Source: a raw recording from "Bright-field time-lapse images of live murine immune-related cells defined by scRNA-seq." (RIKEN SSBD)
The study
The depositors filmed single live mouse cells, then isolated each with an automated cell picker and profiled it by single-cell RNA sequencing, which gave its type. One set covers three cell lines (T cell, leukemia, hematopoietic progenitor); the other covers primary blood CD4+ T, CD8+ T and B cells.

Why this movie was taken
It is one of many recordings in a collection pairing label-free images with a sequencing-defined cell type; it was not chosen for a particular event. This cell was assigned to the leukemia line; the lines were apparently imaged as a mixture (inferred from the file name). Single panel, greyscale transmitted light, one focal plane, 20x objective; brightness is optical contrast and depends on focus, not a reporter. 30 frames, 1 min apart, 0 to 29 min. Field 32 x 32 µm, enlarged 4x to 0.08 µm per pixel, with fixed contrast. The crop appears re-centred on the cell in each frame, so travel across the dish cannot be read. No treatment or control is recorded; medium, temperature and substrate are unknown. Any other cell in view is of unknown type.

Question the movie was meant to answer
No specific question is stated; descriptively, what are the cell's outline, surface and internal texture like, and do they change over 29 min?

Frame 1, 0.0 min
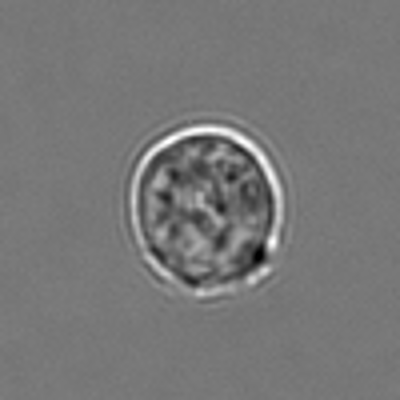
This is a single mouse leukemia-line cell, a blood-lineage cell that in culture usually grows in suspension. In such cells a contractile actin-myosin cortex under the plasma membrane, working against internal pressure, keeps the body near-spherical, while local actin assembly or membrane detachment can push out ruffles or blebs. A large nucleus typically fills most of the volume, leaving mitochondria, vesicles and granules in a thin surrounding cytoplasm. Nothing is labelled and no treatment is recorded, so the half hour ahead tests only how steady the cell's shape, surface and interior are at rest.

At the start the cell is intact and rounded, about 12 by 13 µm, with a smooth, continuous margin around most of its circumference, as expected of a cortex under even tension and little spreading on the dish. One side is less regular: the edge flattens and is interrupted beside a compact, dense-looking spot at the cortex, perhaps a small membrane fold, a short protrusion or a peripheral granule. The interior is mottled with small dark and light patches, probably organelles overlying nuclear chromatin and nucleoli, but I cannot trace a nuclear envelope in this focal plane. The cell has no neighbour, so contacts are not shaping it. One frame cannot show whether the irregular side is active.

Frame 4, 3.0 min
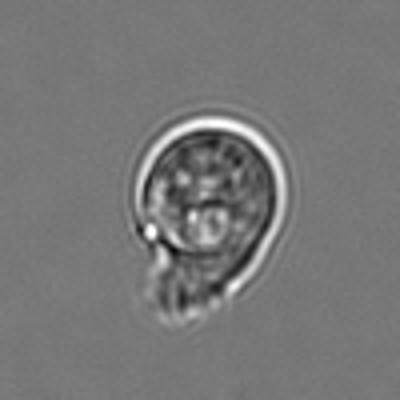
The cell breaks its symmetry within three minutes, pushing a broad protrusion out of one side while the rest of its cortex stays smooth and rounded. The original irregular margin smooths by 1 min as a small notch opens elsewhere, so the dense spot was more likely a transient fold than a lasting structure, unless the cell rotated. By 2 min a faint, thin sheet spreads from the margin, and by 3 min it is a textured, ragged-edged extension about 5 µm long, continuous with one flank.

Its thinness and uneven edge fit a lamellipodium or ruffle driven by branched-actin assembly better than a smooth, pressure-inflated bleb, though a bleb filling with cytoplasm remains possible. Its later contrast probably reflects thickening or folding. A curved boundary now separates the body from the protrusion, perhaps the nucleus held behind it. In other leukocytes such polarity often precedes crawling, but displacement cannot be read here.

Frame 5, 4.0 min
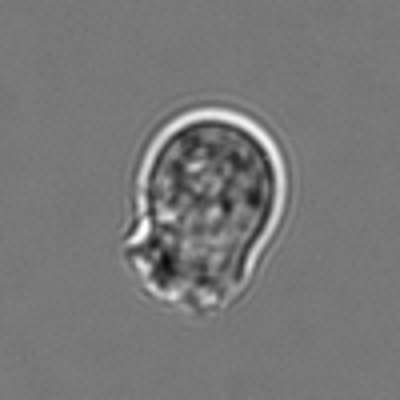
The protrusion has become a broad, continuous part of the cell instead of retracting, so the polarity has now lasted over at least two frames. It spans more of the cell's width and ends in a lobed edge, with a new pointed fold at one corner, while overall length stays near 16 µm. The front is therefore reshaping sideways more than advancing, as expected if actin assembles at some points along the edge while others fold back.

The opposite flank has turned from straight to slightly concave, giving a shallow waist behind the front, and the rest of the cortex remains smooth. Probably actomyosin tension holds the body round while cytoplasm moves forward. The curved boundary at the protrusion's base is gone and mottled texture runs across it, which weakens my suggestion that it marked the nucleus. It may have been old cortex left behind a bleb and then dismantled, so a mixed bleb-and-ruffle front is plausible, though rotation or a focus change could also hide it.

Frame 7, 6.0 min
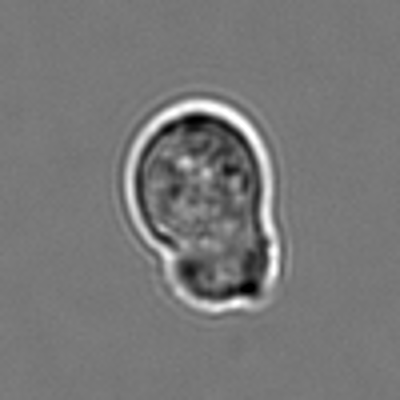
The cell is rebuilding its front while keeping its polarity. By 5 min the broad lobed edge has collapsed into ragged folds at the narrowed end of the body, with only a faint thin sheet beyond them. Within the next minute a fuller, rounder lobe, about 9 µm wide, occupies the same pole. So the front I described as lasting instead of retracting is better seen as cycling at a persistent site.

The new lobe's mostly smooth edge and rapid appearance make pressure-driven flow of cytoplasm into a bleb-like protrusion more plausible than before, although the preceding sheet still fits actin-driven ruffling. A waist now indents both flanks, with a short inward spur of margin on one side. This could be contracting cortex, or older cortex the lobe has bulged past. Dense patches inside the lobe are probably folds or carried-in organelles. The lobe sits closer to the formerly concave flank, so the active site may have shifted, though cell rotation could look the same.

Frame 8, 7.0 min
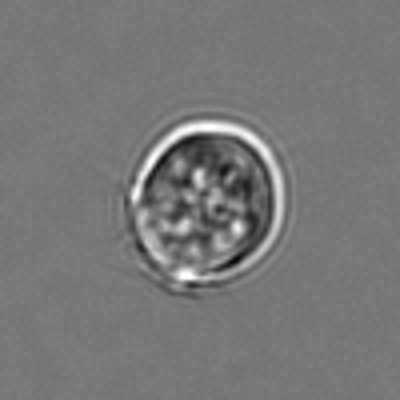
The cell loses its elongated polarity within one minute. The broad lobe and waist disappear, and the outline shortens from about 17 µm to a near-round 12 by 13 µm, close to its starting shape. Cytoplasm that filled the lobe has probably been drawn back into the body by a contracting actin-myosin cortex, as happens when blebs retract. Alternatively, the cell rolled so that the lobe now points along the viewing axis, hiding it rather than removing it.

Surface activity has not ceased. Between two points on the side that includes part of the former lobe pole, the smooth margin gives way to a thin, faint rim, roughly 1 µm wide. It resembles the sheet seen before the first large protrusion, so it could be a new ruffle or bleb, or a remnant of the old front. The internal patches look coarser and sharper, perhaps because organelles are repacked in the rounder body, but a focus change could do the same.

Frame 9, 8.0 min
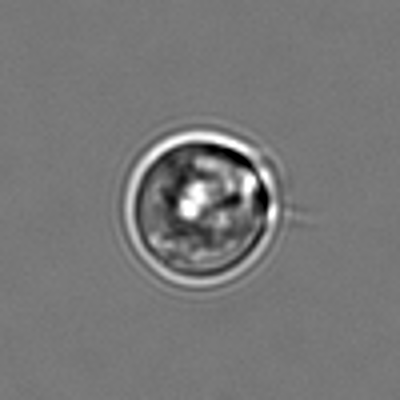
The cell is rounder still in outline and keeps only a small irregular patch at its margin, though membrane may still be active on a face that lies out of profile. The thin rim seen a minute ago is gone, leaving smooth cortex on that side, so it was a short-lived ruffle or bleb remnant, unless the cell rolled. The body, about 12 µm across, is nearly circular, consistent with cortical tension drawing in the remaining protrusion.

On almost the opposite side, the margin is now broken by a notch and compact dense-looking folds. A faint process about 3 µm long points outward beside them, perhaps a filopodium or a retraction fibre left by withdrawing membrane, though stray debris is possible. If this is new activity, it weakens my idea of a persistent protrusive site; if the cell rolled, it could be the old site carried around. The interior pattern has also been replaced by a few coarse, high-contrast central patches, while the smooth margin keeps its contrast, which argues against a simple focus shift. A fold or lobe lying over the face of the body could look like this, as out-of-plane protrusions do in other recordings of this line, so part of the lost lobe may be hidden instead of withdrawn.

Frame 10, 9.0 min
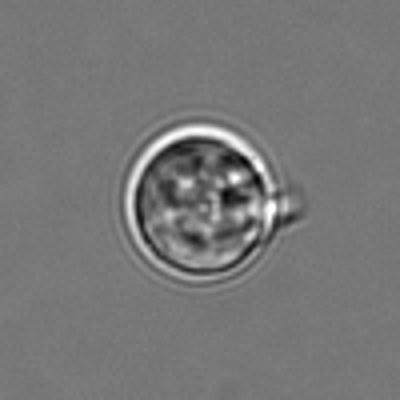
The cell is protruding again, but on a small scale. A short fan-shaped extension, about 3 µm long and nearly as wide at its base, now projects from where the faint process stood a minute ago. The process has probably widened into a small ruffle through branched-actin assembly, or a nearby membrane fold has unfurled around it. This makes my stray-debris explanation less likely. The ragged, tapering outline fits a sheet or fold better than a smooth, pressure-inflated bleb.

The notch and dense folds beside this site have largely smoothed out, so their membrane may have fed the extension. The body stays circular, about 12 µm across and without a waist, so little cytoplasm has moved forward and cortical tension still dominates. The coarse bright central patches have given way to finer mottling, perhaps through a focal shift. A dense patch near the protrusion stays roughly in place, which argues weakly against a large roll over this minute.

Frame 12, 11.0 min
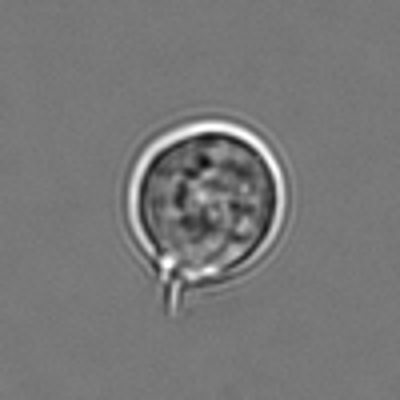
The cell withdraws one small protrusion and within a minute shows another about a third of the way around its circumference. By 10 min the fan-shaped extension has shrunk to a faint trace about 1 µm long, while the neighbouring margin is slightly angular and folded, so its membrane was probably drawn back onto the cortex. By 11 min that side is smooth, and a straight, narrow process about 3 µm long stands out elsewhere, with compact folds and a ruffled edge at its base.

Its parallel sides suggest an actin-supported spike, a retraction fibre, or a thin ruffle seen edge-on, rather than a bleb. It could be newly assembled at a different site, or the old fold carried round as the cell rolled; the interior mottling is rearranged in each frame and cannot decide this. The body remains about 12 µm across and nearly round, so cortical tension still contains the cytoplasm and this activity has not yet restored the earlier whole-cell polarity.

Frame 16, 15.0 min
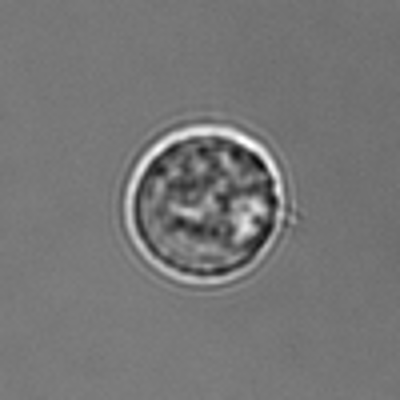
The cell withdraws its last protrusion, spends about two minutes as a smooth sphere, and then begins a small new surface disturbance. By 12 min the narrow process has shortened from about 3 to 1 µm and sits on a tapered base with straightened margin beside it, probably as its membrane is drawn back into the cortex. At 13 and 14 min the margin is unbroken all round, the quietest state so far, consistent with cortical tension dominating. A protrusion pointing along the viewing axis would be hidden, however.

By 15 min a faint, speckled process about 1.5 µm long projects roughly a quarter-turn from the old spike, beside a slight notch. Just inside lies a coarse patch absent a minute earlier, perhaps folded membrane seen face-on or clustered organelles. This may be a new ruffle or the old site rolling back into view; adhering debris is also possible. The body stays about 12 µm across, so little cytoplasm has moved outward.

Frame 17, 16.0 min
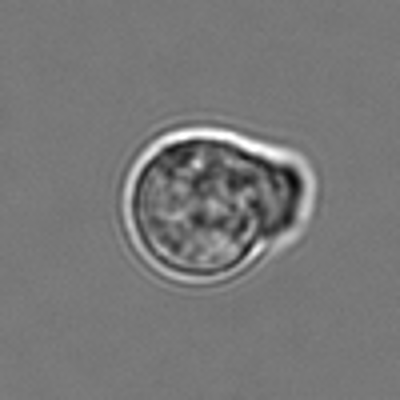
The cell regains whole-cell polarity within one minute, pushing out a broad lobe where only a speckled process showed before. The lobe is about 7 µm wide at its base and extends roughly 3 µm past the round body, lengthening the cell from about 12.5 to 15 µm. The body narrows by at most about 0.3 µm, near the limit of resolution but about what filling such a lobe would cost a closed volume. Cytoplasm has therefore probably flowed into it, ending the period when cortical tension kept surface activity small.

Its mostly smooth, blunt outline again suggests a pressure-driven bleb where cortex weakened or membrane detached, although actin may be shaping its slightly angular front. One flank tapers into the body; at the other, the body margin curves inward past a sharp notch, resembling the earlier spur and perhaps marking old cortex that the lobe has bulged past. Emergence beside the small process makes debris less likely as its explanation. Alternatively, a lobe hidden along the viewing axis rolled into profile, and the rearranged interior cannot exclude that.

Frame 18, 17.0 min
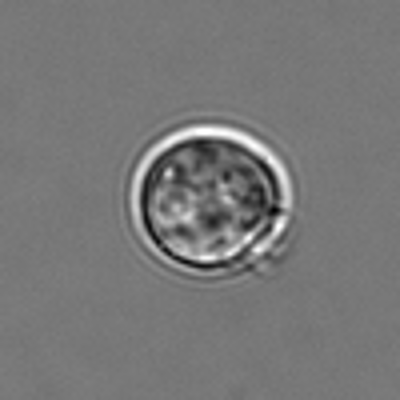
The cell loses its new polarity almost as soon as it forms: the broad lobe is gone within a minute and the body is nearly round again, about 12 by 11 µm. Its cytoplasm has probably been drawn back as actin-myosin cortex reassembled under the lobe membrane and contracted. The lobe was absent at 15 min, so it lasted under two minutes, a lifetime that suits a bleb and is shorter than the first episode of polarity.

The collapse again leaves a thin rim, about 1 µm wide, as it did at 7 min. Here it covers a flattened stretch of margin between two notches, with faint folds just outside, probably slack membrane not yet taken up or a new ruffle. It lies beside the former lobe, toward its notched flank. A bright internal granule, if it is the same one, shifted around the cell in the opposite sense, so simple in-plane rotation does not explain both changes. A lobe rolled onto the viewing axis remains possible.

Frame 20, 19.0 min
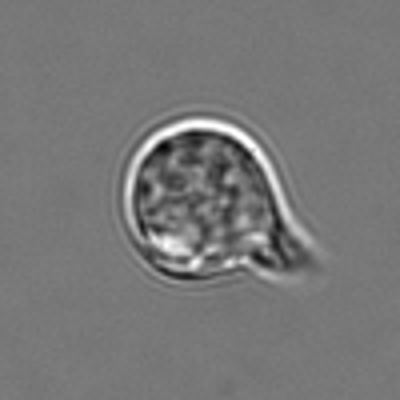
The cell pushes out a ragged membrane fan, then gathers it into a narrow, tail-like process. By 18 min the fan is about 6 µm wide at its base and reaches 4–5 µm beyond the body, with fine spikes and folds that fit branched-actin ruffles and filopodia better than a smooth bleb. It grows where the thin rim lay, so that rim was probably an early ruffle, or slack membrane that fed one.

By 19 min the process is still about 5 µm long, but it tapers, with lengthwise folds and a faint tip. One flank runs straight into it while the other pinches inward, as if actomyosin tension were bundling the sheet. This resembles a leukocyte's contractile rear, or uropod, so my earlier use of "front" for protruding poles assumed a direction I cannot read. A sheet turned edge-on would also look narrower, but a bright internal patch stays near the same cortex between 18 and 19 min, arguing weakly against a large roll.

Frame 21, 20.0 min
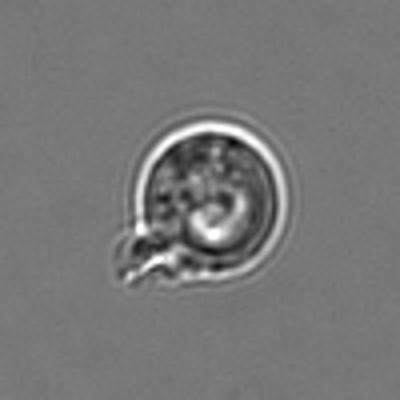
The cell has lost the tapered tail from its profile within a minute, and a short, folded protrusion now stands a little over a quarter-turn around the circumference. The old site is smooth and rounded, so its membrane and cytoplasm have probably been drawn in by contracting cortex, unless the tail swung over the face of the body. The new protrusion is about 5 µm wide at its base and 3 µm long, with a lengthwise ridge and a notch at one flank, which suits a ruffle or gathered membrane better than a smooth bleb. The body is round again, about 12 µm across. My uropod comparison is weakened, since the tail did not persist as a stable rear.

The bright patch has been replaced by a deeper, strongly contrasted hook, which does not match simple in-plane rotation, but an oblique roll could explain both changes. A smooth dark arc curves around the hook, just inside the cortex. The hook may be a fold or protrusion lying above or below the body, with the arc as its optical fringe, since out-of-plane protrusions make similar patches in other recordings of this line. A nuclear boundary with an indentation or organelle cluster is possible too, but nothing here marks the nucleus.

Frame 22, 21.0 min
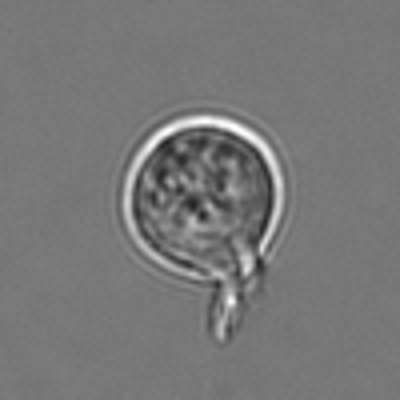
The cell keeps a folded protrusion but now gathers it into a narrow, tail-like process about 5 µm long and 2–2.5 µm wide, with a shorter stub beside it, about a sixth of the circumference from the site seen a minute ago. The old site has rounded into smooth cortex. The new process stands near margin that was already beaded with small folds, so activity may have spread sideways along the cortex, although the cell could have turned.

Both body flanks straighten as they converge on the process, giving a slight teardrop, and a bright ridge runs along it. This resembles the 19 min tail, and actomyosin tension is probably gathering slack membrane at one pole, although a ruffle seen edge-on is possible. The body remains about 12–13 µm across, so little cytoplasm has moved out.

The hook and dark arc have given way to fine mottling, which weakens my reading of the arc as a lasting nuclear boundary; an oblique roll or focus shift could hide both.

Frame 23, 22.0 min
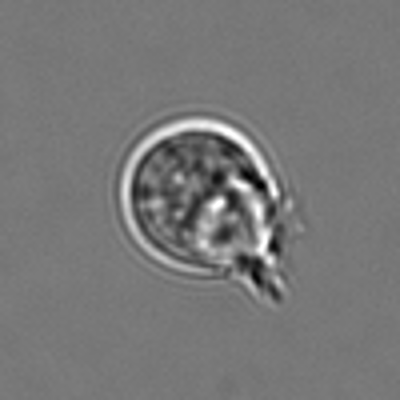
The cell keeps its protrusive pole for another minute but rebuilds it, and the disturbed surface spreads along one flank. The 5 µm tail has gone from its former position. A folded process about 4 µm long, with a wider base, now stands where the short stub was, roughly 25-30° away. The stub may have grown as the tail withdrew, or actomyosin tension may have gathered both into one bundle; a small turn of the cell is also possible.

Beside it, about 4-5 µm of previously smooth margin has become flattened and broken, with tiny specks just outside that could be filopodial tips, ruffle edges or adhering debris. The rest of the cortex stays smooth and the body about 12 µm across, so little cytoplasm has moved outward.

High-contrast bands now arch through the body toward the process. They recall the 20 min hook but run on into surface folds, which favours reading both as membrane folds lying over the cell's face instead of a nuclear indentation, though clustered organelles or a focus shift remain possible.

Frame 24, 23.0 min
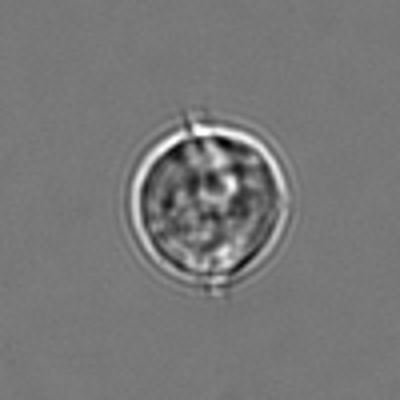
The cell withdraws its folded process within a minute and rounds up again, to about 12-13 µm across, probably as contracting cortex gathers the slack membrane back in. The broken flank has also smoothed, leaving only a faint corner in the margin, so its outer specks were more likely short-lived membrane tips than firmly attached debris.

Activity is now split between two small sites on nearly opposite sides: a notch with a tiny folded edge, and a stub about 1 µm long, roughly 30-35° around from the old process. Straightened margin beside the stub could be a remnant of the earlier taper. A simple in-plane turn cannot carry the adjacent disturbances of the last frame to opposite poles, so at least one site is probably new, or has rolled into view from a hidden face.

The arching bands have given way to a partial ring about 2.5 µm across, perhaps folded membrane or a process seen end-on; a vacuole, nuclear feature or focus change is also possible.

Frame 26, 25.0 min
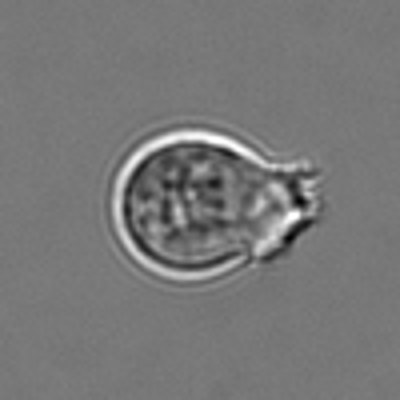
The cell regains whole-cell polarity in two steps, a thin sheet first and a thicker protrusion second. By 24 min both small sites have smoothed, and a faint, ragged fan about 3 µm long rises close to the weak corner left by the broken flank. That corner was therefore probably still active membrane, although a roll could have brought a hidden site there. The body margin still runs behind the fan, so little cytoplasm had entered it.

By 25 min the protrusion is about 8 µm wide at its base, the cell is about 16 µm long, and mottled texture continues into it without that boundary. Cytoplasm has probably flowed forward as cortex at the base opened, while actin assembly may maintain the spiky, folded end; a smooth bleb alone fits poorly. One flank joins it in a concave curve; the other ends at a sharp notch, as at 16 min. This repeats the early sheet-then-thickening sequence, so ruffling may sometimes prepare a site for larger outflow, but not always: the fans at 9 and 18 min gave way to a trace and a narrow tail. The ring is gone, which argues against a stable vacuole, though focus could hide one.

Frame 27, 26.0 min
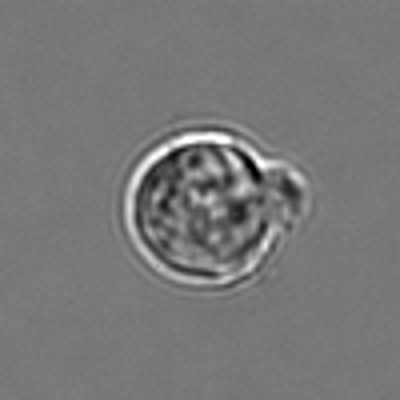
The cell keeps the same protrusive pole in a third successive frame but draws most of the outflow back, shrinking a broad, spiky extension to a rounded lobe about 5-6 µm wide and 3 µm long. The body regains a near-round outline about 12 µm across and total length falls to about 14.5 µm, so cytoplasm has probably returned under cortical contraction. The former sharp-notched flank is now slightly flattened margin with a faint doubled edge, perhaps slack membrane being taken up.

The lobe's blunt, mostly smooth cap suits a bleb better than the folded end it replaced; it may be the old protrusion rounding up or a new bleb at its base. Body margin curves inward from both sides behind it, leaving a neck about 3 µm wide, as if cortex were closing around the opening. That resembles the spurs at 6 and 16 min. The coarser internal patches could reflect repacked organelles, rolling or a focus shift.

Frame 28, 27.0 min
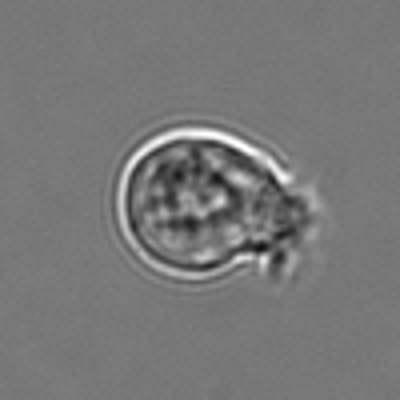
The cell reopens its protrusive pole instead of sealing it off, so polarity at roughly this site has now persisted, in changing form, through four successive frames, or at least three minutes. The narrow neck of a minute ago is gone: the body widens into a protrusion about 6-8 µm across at its base, and the cell lengthens to about 16 µm. My reading of cortex closing around the opening was therefore wrong, or the closure was quickly reversed. Cytoplasm has probably flowed outward again as cortex at the neck gave way or was dismantled.

The smooth lobe has become a ragged end with a faint fringe and a compact folded knob at one corner, which suits actin-driven ruffling over a bleb-like base. One flank runs straight into it while the other curves inward, probably under actomyosin tension, giving a teardrop shape. Finer texture fills the protrusion and coarser patches stay in the round body, perhaps small organelles moving ahead of a retained nucleus, though focus could contribute.

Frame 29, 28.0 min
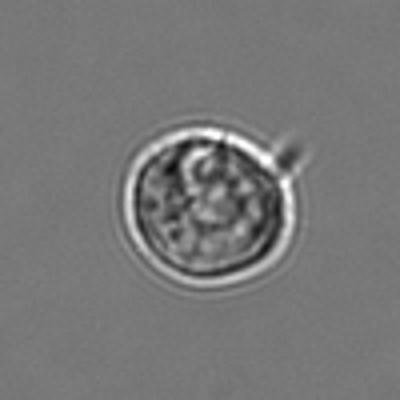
The cell loses its whole-cell polarity again within a minute, ending a run of four frames, at least three minutes, at one pole. It shortens from about 16 µm to a near-round body about 13 by 12 µm, and smooth margin now closes most of the former opening. Contracting cortex has probably driven cytoplasm back into the body, although a lobe rolled onto the viewing axis would also be hidden.

What remains outside is a narrow process, about 3 µm long and 2 µm wide, near the end of the formerly straight flank and away from the lost knob. It may be the old protrusion's membrane gathered into a stalk, or a new ruffle seen edge-on. The margin breaks almost cleanly at its base, so little cytoplasm probably enters it.

A hook-shaped patch appears inside the body, smaller and fainter than the one at 20 min and in a different place, this time just beneath a small cortical notch. That pairing favours an infolded or overlying membrane fold over a nuclear indentation, though organelles or focus could contribute. It need not be the same structure.

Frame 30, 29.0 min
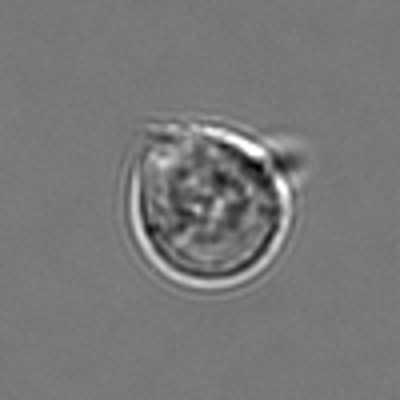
The cell ends the recording with two active sites, opening a second disturbed patch of surface while keeping its narrow process. The process stays about 3 µm long at nearly the same place, though its edges are more diffuse. A little over a quarter-turn away, about 5 µm of previously smooth margin has become a thin, folded corner, probably an early actin-driven ruffle or membrane loosening from the cortex. The rest of the body remains rounded, so little cytoplasm has moved outward.

The hook has gone, and a small coarse patch now lies beneath the new corner, not far from the hook's former position. A fold on the cell's face may therefore have unfurled or rolled into profile, modestly supporting the membrane-fold reading. The steady process argues against a simple in-plane turn, but not against an oblique roll.

Over 29 min, this cell repeatedly rounded up and protruded without keeping a stable front or rear. Why, and whether it moved, cannot be read here.

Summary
This leukemia-line cell alternates between a nearly round, contracted state and brief outward protrusion. Probably, actin-myosin tension keeps the body about 12 µm across while local actin assembly raises ruffles and cortical weakening lets cytoplasm push out blebs; none of these molecules is labelled. The cell began round with one irregular patch (0 min), spread a thin sheet at 2 min, and formed a broad protrusion that was remodelled from 3 to 6 min. It was round in outline by 7-8 min, made small fans and spikes until 12 min, and was smooth at 13-14 min. A broad lobe appeared at 16 min and was gone at 17 min. Ruffles and tail-like folds then appeared at several sites from 18 to 22 min, with rounding at 23 min. A second sustained episode began as a sheet at 24 min and kept roughly one pole until 27 min. The cell rounded again at 28 min and ended with two active patches. Rolling, or a protrusion pointing along the viewing axis, could mimic some of these changes.

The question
The movie answers the descriptive question partly. The outline is clear: the body is nearly round, about 12-13 µm across, and lengthens to about 14.5-17 µm when a large protrusion forms (3-6, 16 and 25-27 min). Most of the surface stays smooth, while one or two small regions carry folds, spikes, sheets or lobes; only 13-14 min look smooth all round. So outline and surface change within single minutes, without a steady trend. The interior is mottled, and frames one minute apart are little more alike than frames far apart, so rolling, focus and organelle movement cannot be told apart. Nucleus and organelles cannot be identified. The cell should not be taken as typical of its line: three other recorded leukemia-line cells stay elongated for most or all of the same half hour (median length-to-width about 1.5-2.0, against 1.1 here), while one T-line cell is nearly as round (about 1.2).

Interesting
1. A thin sheet precedes a thick protrusion at 2-3, 5-6 and 24-25 min. Ruffling may loosen the cortex or supply membrane for cytoplasmic outflow. It is not a rule: the fans at 9 and 18 min led to none, and at 5 min the cell was already elongated. Confidence is low to moderate for the sequence, low for cause. Image F-actin and membrane every few seconds, then inhibit Arp2/3. If sheets prime outflow, both should fall; but losing Arp3 in T cells weakens the cortex and promotes blebbing (PMC7028084), so persistent or increased outflow would mean that blebs can form without sheets.

2. Large protrusions disappear from profile within a minute (6-7, 16-17 and 27-28 min), each leaving a rim or narrow process. Bursts of myosin contraction could gather slack membrane that seeds the next ruffle, as the rim at 17 min perhaps did at 18 min; the rim at 7 min, however, vanished while activity appeared almost opposite. Confidence is low, because rolling can hide a lobe. Three-dimensional imaging with a myosin reporter, and ROCK or myosin inhibition, would test it; myosin contraction also drives bleb formation (PMC9337749), so fewer blebs and slower retraction must be scored separately.

3. Coarse, high-contrast patches fill the body at 8, 20 and 22 min while the smooth margin keeps its contrast, and a smaller, fainter hook lies beneath a cortical notch at 28 min. They may be folds or protrusions lying above or below the body instead of nuclear features; protrusions that leave the focal plane look similar in another cell of this line. If so, the cell is less quiet at 8 min than its round outline suggests. Confidence is low to moderate. Confocal stacks with membrane and DNA dyes would distinguish these.

